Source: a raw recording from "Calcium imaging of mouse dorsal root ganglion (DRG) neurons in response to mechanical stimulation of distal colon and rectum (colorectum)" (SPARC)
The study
The authors remove the mouse colorectum with its spinal nerves and attached DRGs, keep them alive in warm Krebs solution, and stimulate the colorectum mechanically, then chemically, to characterize colorectal sensory neurons and locate them among the ganglia.

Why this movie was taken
It is one of many recordings across ganglia, animals and stimuli, not chosen for what it shows. It films the T12 DRG of mouse 20200630 (female, 25.9 weeks, saline group), widefield. VGLUT2 sensory neurons express the calcium sensor GCaMP6f (brighter when calcium rises). The stimulus, read from the file name, is probably graded colorectal distension (15 to 60 mmHg); onset times are not recorded. Top: fluorescence as deposited, reduced in size. Bottom: the same field, aligned, showing each spot's rise over baseline relative to its surroundings (black none, white 4%), lightly smoothed; it hides field-wide changes, and focus shifts, movement, debris or dust can light it up. The 175 frames cover about 35 s (timing inferred from this mouse's other recordings); one frame in 12 was kept, so brief events can be missed. Scale not recorded. Only a small share of a ganglion's neurons serve the colon.

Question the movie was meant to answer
Does calcium change in any neurons of this ganglion during the recording, and if so where and when?

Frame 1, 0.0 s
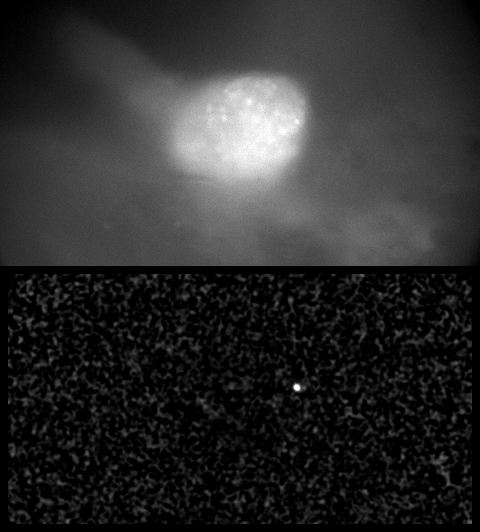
The T12 ganglion houses the cell bodies of sensory neurons, each with one axon that splits, one branch running to peripheral tissue and the other into the spinal cord. It appears as a bright oval continuous with a dimmer strand, probably its spinal nerve or root. A few of its neurons probably reach the colorectum through the splanchnic nerves; most serve skin, muscle or other viscera. In other work, stretching the gut wall opens mechanosensitive channels in the endings, and spikes invading the soma open voltage-gated calcium channels, so GCaMP6f brightens within a fraction of a second and fades over about a second once firing stops. Distension, if that is the stimulus, should therefore pick out the few stretch-sensitive colorectal neurons.

One spot is already well above its baseline in this first frame, at the ganglion's margin away from the strand, where the raw image shows a compact bright point. It is probably a neuron with raised calcium, from spontaneous firing, an earlier stimulus or a distension already under way; a speck of debris is not excluded. The other bright somata show no comparable rise, so their brightness probably reflects GCaMP expression, resting calcium and depth. Whether the spot decays like a calcium transient will help decide.

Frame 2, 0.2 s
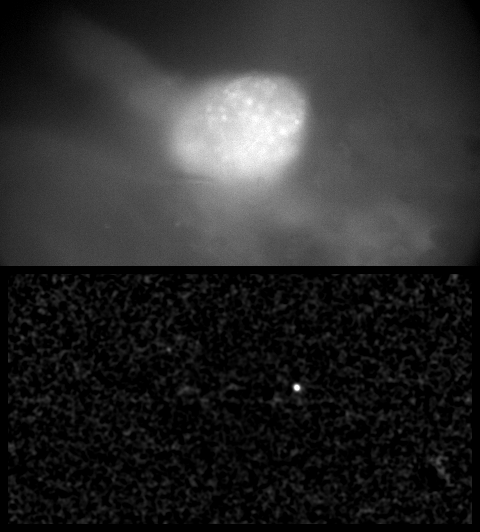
The marginal neuron, if that is what the spot is, still holds its calcium above baseline: its signal stays compact, in the same place and at the top of the display scale, so a modest rise or fall could go unseen. Persistence over 0.2 s fits GCaMP6f, which in other work takes several tenths of a second to lose half its signal after a brief burst, and it fits continued firing equally well. It does not yet separate a neuron from a stationary bright speck.

No other soma joins it. The faint flecks at the strand end of the ganglion are barely above the background flicker and cannot be counted as responses. So no recruitment of further neurons is visible over this interval, either because no effective stimulus has reached their endings or because few T12 neurons here supply the colorectum.

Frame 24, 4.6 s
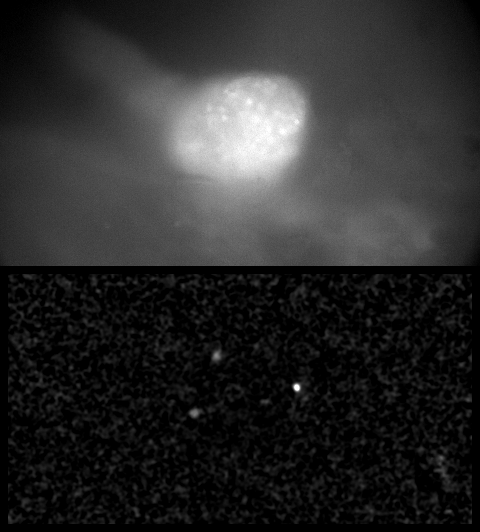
Two more neurons have probably raised their calcium, one after the other. The first, in the lower part of the ganglion on the strand side, starts rising by about 0.6 to 0.8 s, is clear by 2.2 s and still raised at 4.6 s. The second, near the upper margin on the same side, is absent at 4.0 s, faint at 4.4 s and clear at 4.6 s. The first has held for about 4 s, longer than GCaMP6f usually glows after a single brief burst, and it built up over more than a second, so it is probably firing repeatedly. Both signals are weak, partly because out-of-focus light dilutes them. Their staggered onsets could reflect different stretch thresholds during graded distension, or independent spontaneous firing; the second still needs to persist.

The marginal neuron has not decayed to baseline in over 4 s, which argues against the tail of a brief transient. Its signal is strongest near 3.4 s and slightly lower by 4.6 s, as if its firing varied, and the ganglion hardly moves meanwhile, so a displaced bright particle is now less likely than sustained firing. Most other somata stay quiet.

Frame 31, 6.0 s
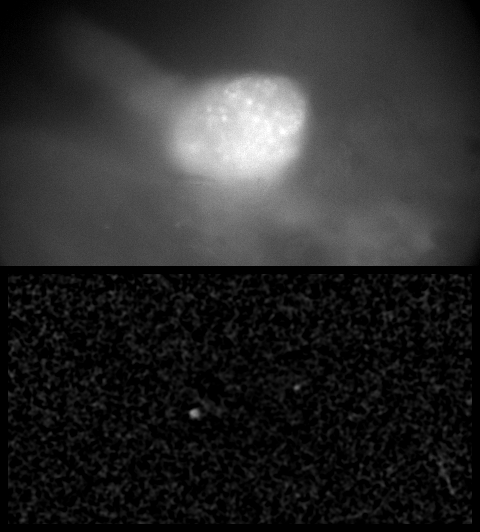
The marginal neuron has probably stopped firing, or slowed sharply, and is now clearing its calcium. Its signal falls from about 4.8 s, is dim by 5.6 s and faint at 6.0 s, and the compact point in the raw image fades with it. A smooth decline with a half-time of about 0.7 s, in one place, fits GCaMP6f releasing calcium as pumps and mitochondria remove it. This weakens the earlier suggestion of a stationary particle, which would not dim like this unless focus changed; nearby somata stay about as sharp, and the slight shift of the ganglion near 5 s is far too small to dim the cell this much.

The upper neuron peaks at 4.8 s and has lost more than half its signal by 5.4 s, with only a trace left at 5.8 to 6.0 s. Such a transient, with a half-decay of about 0.3 s and no plateau, suggests one short burst. The lower neuron stays raised and creeps slightly higher, so it is probably still firing. Its persistence argues against a general focus shift and shows the three are not switching off together. They may differ in adaptation to stretch, or simply be firing independently.

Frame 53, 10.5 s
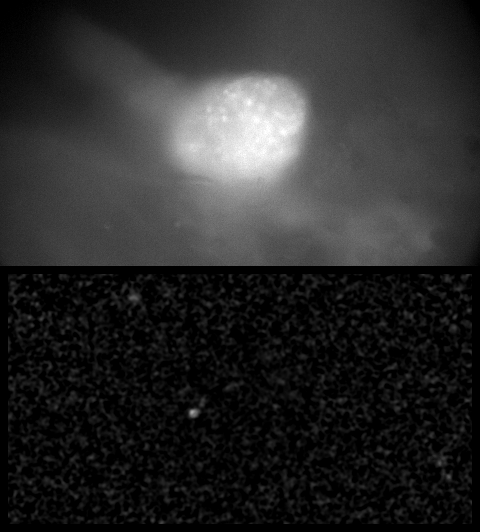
The lower neuron holds its calcium up throughout this interval, now about 10 s after it began to rise, while the upper neuron stays quiet. Its signal gains a little until about 7.4 s and then stays level to 10.5 s, so calcium entry probably balances clearance. Steady firing would do this: in other work, a maintained stretch keeps rectal afferents discharging (PMC3791392), although splanchnic muscular afferents, the kind a T12 neuron could be, are a minority and adapt faster than pelvic ones (PMC6288476). Ongoing spontaneous activity would look similar, and with no visible steps to match to pressure the two cannot be separated. A shift of a bright soma is unlikely, because the ganglion moves slightly several times here without changing the signal.

The marginal neuron completes its decline: a weak tail remains at 6.8 to 7.4 s, baseline is reached at about 8 s, and it does not visibly fire again. This supports a finished calcium transient with slow final clearance. The upper neuron shows no second burst.

A faint fleck beside the lower neuron at 10.5 s is too weak and too brief to call recruitment. Another, outside the ganglion near the strand, does not mark a ganglion soma.

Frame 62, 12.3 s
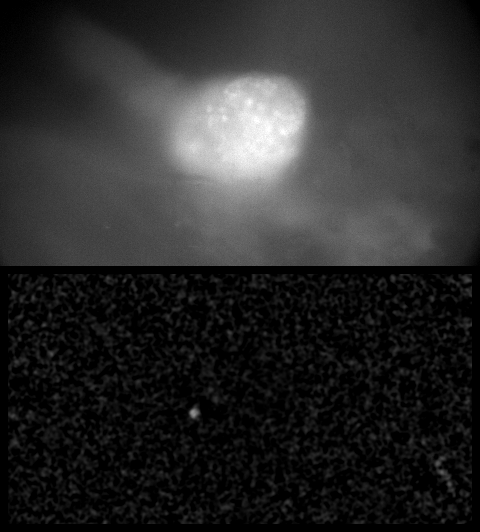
The lower neuron is still holding its calcium above baseline, now about 12 s after it began to rise, and no other ganglion neuron joins it. Its signal stays compact, with no clear dips or steps between 10.5 and 12.3 s. GCaMP6f would show pauses in firing longer than about a second as partial decay, so the neuron is probably firing steadily or in closely spaced bursts. A slowly adapting stretch afferent and a spontaneously active cell would both do this, and the level signal gives no sign of a new pressure step. Displacement of the soma is unlikely, since small movements of the ganglion leave the signal unchanged and its equally bright neighbours show no such signal.

The faint fleck beside it is gone by 10.9 s, which supports not counting it as recruitment. A faint, wavering streak lies well outside the ganglion, on the side away from the strand; it probably comes from surrounding tissue or debris shifting slightly, not from a sensory cell body.

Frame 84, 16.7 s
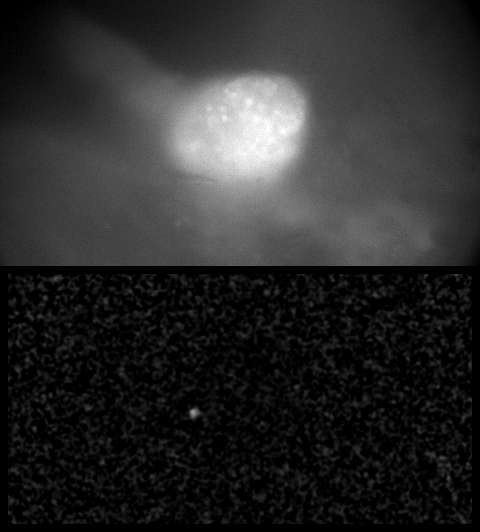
The lower neuron still holds its calcium above baseline, now about 16 s after it began to rise, and remains the only ganglion cell with a clear signal. Its level stays nearly flat, with differences no larger than the flicker, so calcium entry and clearance probably remain in balance, as in tonic firing.

Such flatness is informative. A stretch afferent followed through rising pressure steps would be expected to fire faster at each step and let its calcium sag between them; in S1 and T13 ganglia of other mice filmed during labelled distension, some neurons rise and dip about every 6.5 s. No such rhythm appears here. Either the pressure is being held, the firing is not driven by distension, or the indicator is near saturation in this soma, which out-of-focus light could disguise as a small rise. The signal has stayed even through repeated small movements of the ganglion, which makes displacement an unlikely explanation.

The upper neuron stays silent, and so does the marginal neuron until about 16.7 s, when a barely visible trace appears at its site. The streak outside the ganglion comes and goes, as expected of shifting tissue or debris.

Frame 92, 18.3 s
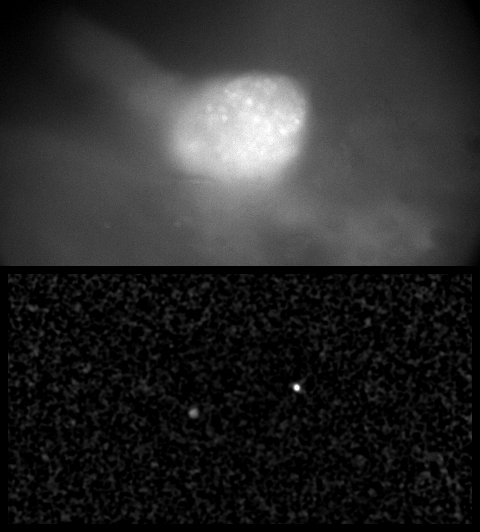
The marginal neuron has probably begun firing again, after about 8.5 s at baseline. Its signal returns at the same place on the ganglion's edge away from the strand: barely detectable at 16.7 to 16.9 s, clear by 17.3 s, and close to the top of the display scale by 18.1 to 18.3 s, with a compact bright point reappearing in the raw image. GCaMP6f peaks within a fraction of a second after a single brief burst, so a climb lasting over a second suggests calcium building up through a train of spikes. A second rise at one spot, after a smooth decay, favors a repeatedly active neuron over a particle, and the ganglion moves too little here for displacement to produce it.

The lower neuron stays raised but looks slightly weaker from about 17 s, perhaps because its firing is slowing. Two cells moving in opposite directions argue against a shared focus shift. The marginal neuron's return could mark renewed stretch or intermittent spontaneous firing; no wider recruitment accompanies it.

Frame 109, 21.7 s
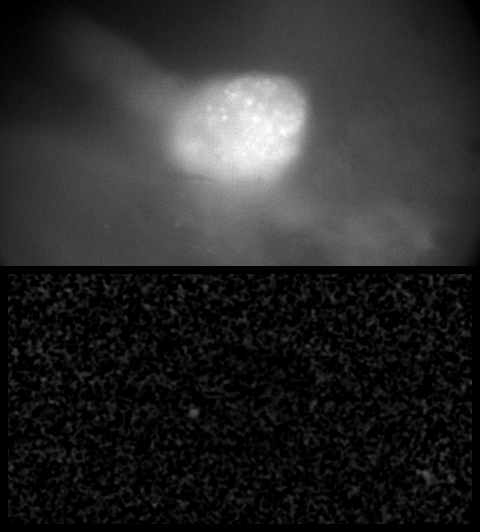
The marginal neuron has probably ended a second bout of firing and cleared its calcium. Its signal is still near the top of the display scale at 18.9 s, dim by 19.5 s, faint at 20.1 s and at background by about 20.9 s, and the compact bright point in the raw image fades with it. The fall again has a half-time of roughly half a second, close to the first episode, fitting GCaMP6f following calcium removal once spikes stop. Calcium climbed for only about 2 s this time, against at least 5 s held high in the first episode, so the cell appears to fire in separate bouts. Those could follow repeated stretch, gut contractions or an intrinsic rhythm; two episodes cannot tell which.

The lower neuron weakens slowly to about 20.2 s, loses roughly a quarter of its remaining rise within half a second, then holds a lower level to 21.7 s. A drop followed by a new plateau suggests that its firing rate stepped down without stopping; bleaching would not produce such a step. No other ganglion neuron shows a sustained rise; a diffuse haze beside the lower neuron near 20.9 s is brief, and the diffuse patch well outside the ganglion is probably moving tissue.

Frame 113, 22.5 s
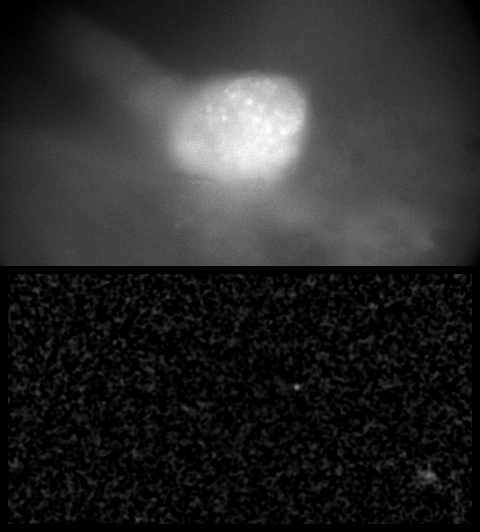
The lower neuron sharply reduces its firing again, after holding its calcium up for more than 20 s. Its signal holds steady but weak to 21.9 s, drops between 21.9 and 22.3 s, and is then a residue close to the background flicker, a minor fraction of its plateau that is still slightly above baseline at 22.5 s. This drop is fast enough for GCaMP6f to be following calcium clearance, and too fast for bleaching. Together with the earlier step down, it suggests firing that falls in stages, as in an adapting stretch afferent, one whose stimulus is being released, or a spontaneously active cell running down.

A compact signal appears at 22.5 s on the margin away from the strand, at the marginal neuron's site, with almost nothing there at 22.3 s. If it persists, the cell has begun a third bout after only about 1.5 s at baseline, against about 8.5 s before, so its bouts are not evenly spaced. The patch outside the ganglion strengthens, probably as tissue there moves.

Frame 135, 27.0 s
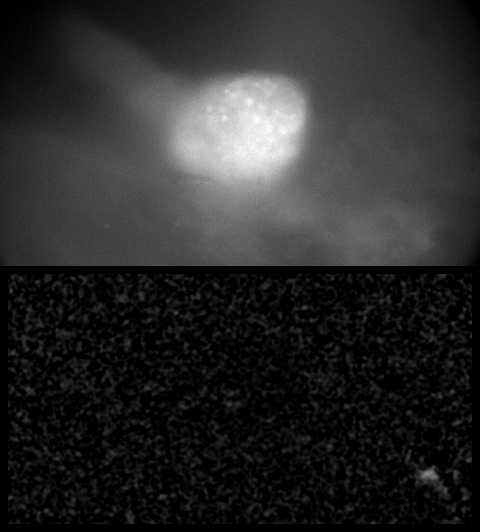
The marginal neuron has probably completed a third bout of firing, so the faint return at 22.5 s was a real onset. Its calcium jumps to more than half its peak by 22.7 s, pauses until about 23.2 s, climbs again to the top of the display scale by 24.5 s, then is dim by 25.5 s, faint at 26.1 s and back to background by about 27 s, while the compact point at the ganglion's edge brightens and fades with it. Two stages of rise suggest an initial burst followed by a longer train, and the fall, with a half-time of about 0.65 s, fits clearance once spikes stop.

This bout resembles the second in size and decay but starts more abruptly, which still favors one cell firing in repeated trains. Intrinsic bursting or rhythmic gut contractions could drive it; a single held stretch explains it less easily. The tissue patch outside brightens as the bout begins but stays bright after it ends, so its movement does not track the neuron's signal.

The lower neuron fades from its residue to baseline by about 25 s. This final decay is slower than the marginal cell's, as expected if its firing dwindled before ending or if its soma clears calcium more slowly. No other soma is recruited.

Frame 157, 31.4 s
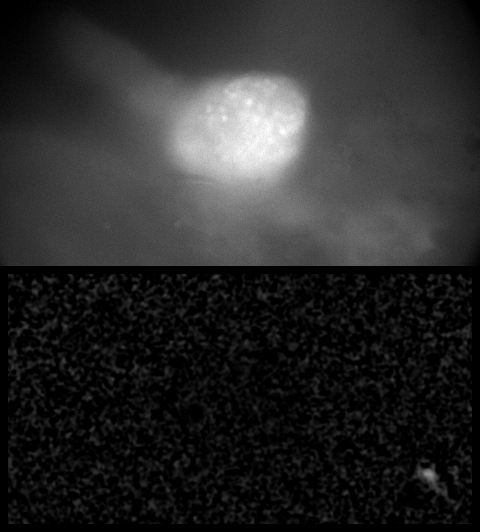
The ganglion is quiet: no neuron shows a calcium rise above the background flicker between 27.0 and 31.4 s. The marginal neuron has now been at baseline for about 4.5 s. That is longer than the roughly 1.5 s before its third bout but shorter than the roughly 8.5 s before its second, so this pause does not show that its bursting has ended. Another bout of a few seconds would have been seen here, although a few isolated spikes could go undetected.

The lower neuron also stays silent, now about 6 s after its last residue faded, which fits firing that stopped rather than paused. If pressure were still stepping upward, this cell or higher-threshold afferents might be expected to fire. Their silence suggests that the stimulus has ended, that these cells have adapted, or that their earlier activity was spontaneous.

The tissue patch outside stays bright while the marginal neuron remains silent, further evidence that the tissue shift there does not produce that neuron's bouts.

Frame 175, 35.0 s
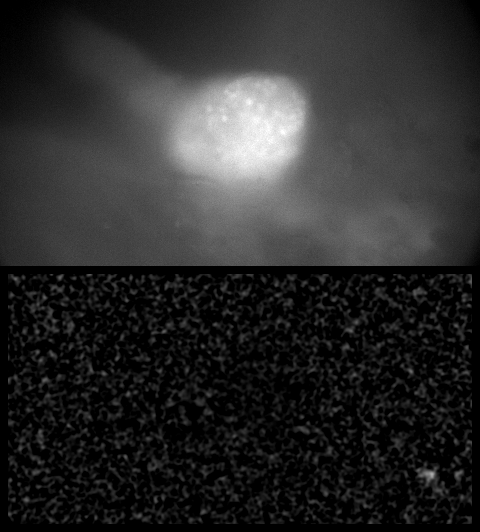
The ganglion stays quiet to the end of the recording, with no soma rising above the flicker between 31.4 and 35.0 s. The coarser flicker across the whole field at 35.0 s is noise, not recruitment. The marginal neuron has now been at baseline for about 8 s, close to its earlier 8.5 s pause, so its bouts may not be over. The lower neuron has been silent for about 10 s, which strengthens the view that its firing ended.

Over the whole movie, calcium probably rose in three neurons: the marginal cell in three separate bouts, the lower cell in one plateau of over 20 s that fell in stages, and the upper cell in one weak transient of 1 to 2 s. So few active cells would fit the sparse labelling of T12 neurons from the mouse distal colon (PMC11263295). However, their timing shows no shared onset or stepwise growth, so the movie alone cannot tie them to distension rather than spontaneous firing; a pressure trace could.

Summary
T12 DRG neurons carry signals from peripheral tissues to the spinal cord. Only a few probably reach the colorectum; tracing from the mouse distal colon labels just scattered cells at T10 to T12 (PMC11263295). Spikes invading a soma let calcium in through voltage-gated channels, and GCaMP6f reports the rise until pumps and mitochondria clear it.

Three neurons probably raised their calcium, while the other visible somata stayed quiet. The marginal neuron was already active at 0.0 s and cleared its calcium between about 4.8 and 8 s. It rose again from about 16.7 to 20.9 s and from about 22.4 to 27 s. Its climbs of about 2 s suggest spike trains, and its falls, with half-times of 0.5 to 0.7 s, suggest calcium clearance after firing ended. The lower neuron began to rise at about 0.6 s, reached a plateau by about 7 s, weakened from about 17 s, dropped near 20.5 and 22.1 s and reached baseline by about 25 s, probably tonic firing that slowed in stages and stopped. The upper neuron gave one weak transient, from about 4.3 s, peaking at 4.8 s and nearly gone by 6 s. After about 27 s no soma rose detectably.

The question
Yes, probably in three neurons, but the movie answers only partly. The marginal neuron is the clearest: its signal is strong at 0.0 s, faint at 6.0 s, absent from about 8 to 16.5 s, and returns twice at one site. The lower neuron is raised at 6.0 and 16.7 s and only a residue at 22.5 s; the ganglion moves too little to explain it by displacement. The upper neuron (4.4 to about 5.8 s) is the least certain because it fires once. By 35.0 s the ganglion is quiet. Brief or field-wide rises could be missed. In S1 and T13 ganglia of other mice under labelled distension, some neurons rise and dip about every 6.5 s; none does here. That weakens a step-by-step stretch response, but without a pressure trace the movie cannot show whether these neurons responded to distension or even supply the colorectum.

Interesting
1. The marginal neuron fires in separate bouts, with pauses of about 8.5 s and 1.5 s. This could reflect gut contractions or intrinsic bursting. I am fairly sure the bouts are real, but unsure of their cause. Recording gut pressure alongside calcium, then blocking contractions with nifedipine, or silencing the nerve between gut and ganglion with local lidocaine, would help separate them. Lidocaine on the nerve silences spontaneous firing that arises in inflamed skin (PMC11017743); nifedipine also blocks L-type channels in the soma.

2. The lower neuron holds calcium up for over 20 s without dips, then falls in stages. It could be a slowly adapting stretch afferent, or a spontaneously active cell. Splanchnic muscular afferents are uncommon and adapt faster than pelvic ones (PMC6288476), which leans toward spontaneous or non-colonic activity. Confidence is moderate. Repeated timed distensions with single-fibre recording, and retrograde tracer from the colon, would test this.

3. The lower neuron starts to weaken near 17 s, as the marginal neuron's second bout begins, and drops at 21.9 to 22.3 s, just before the third. A shared mechanical event or cross-talk through satellite glia could link them, but its drop near 20.5 s has no such partner, so two coincidences are probably chance. Neuron-to-glia dye coupling was absent in 3-month-old mice and seen in a minority of neurons from 8 months (PMC9916822); this mouse is about 6 months. Longer recordings with cross-correlation, then carbenoxolone to block gap junctions, would test this.

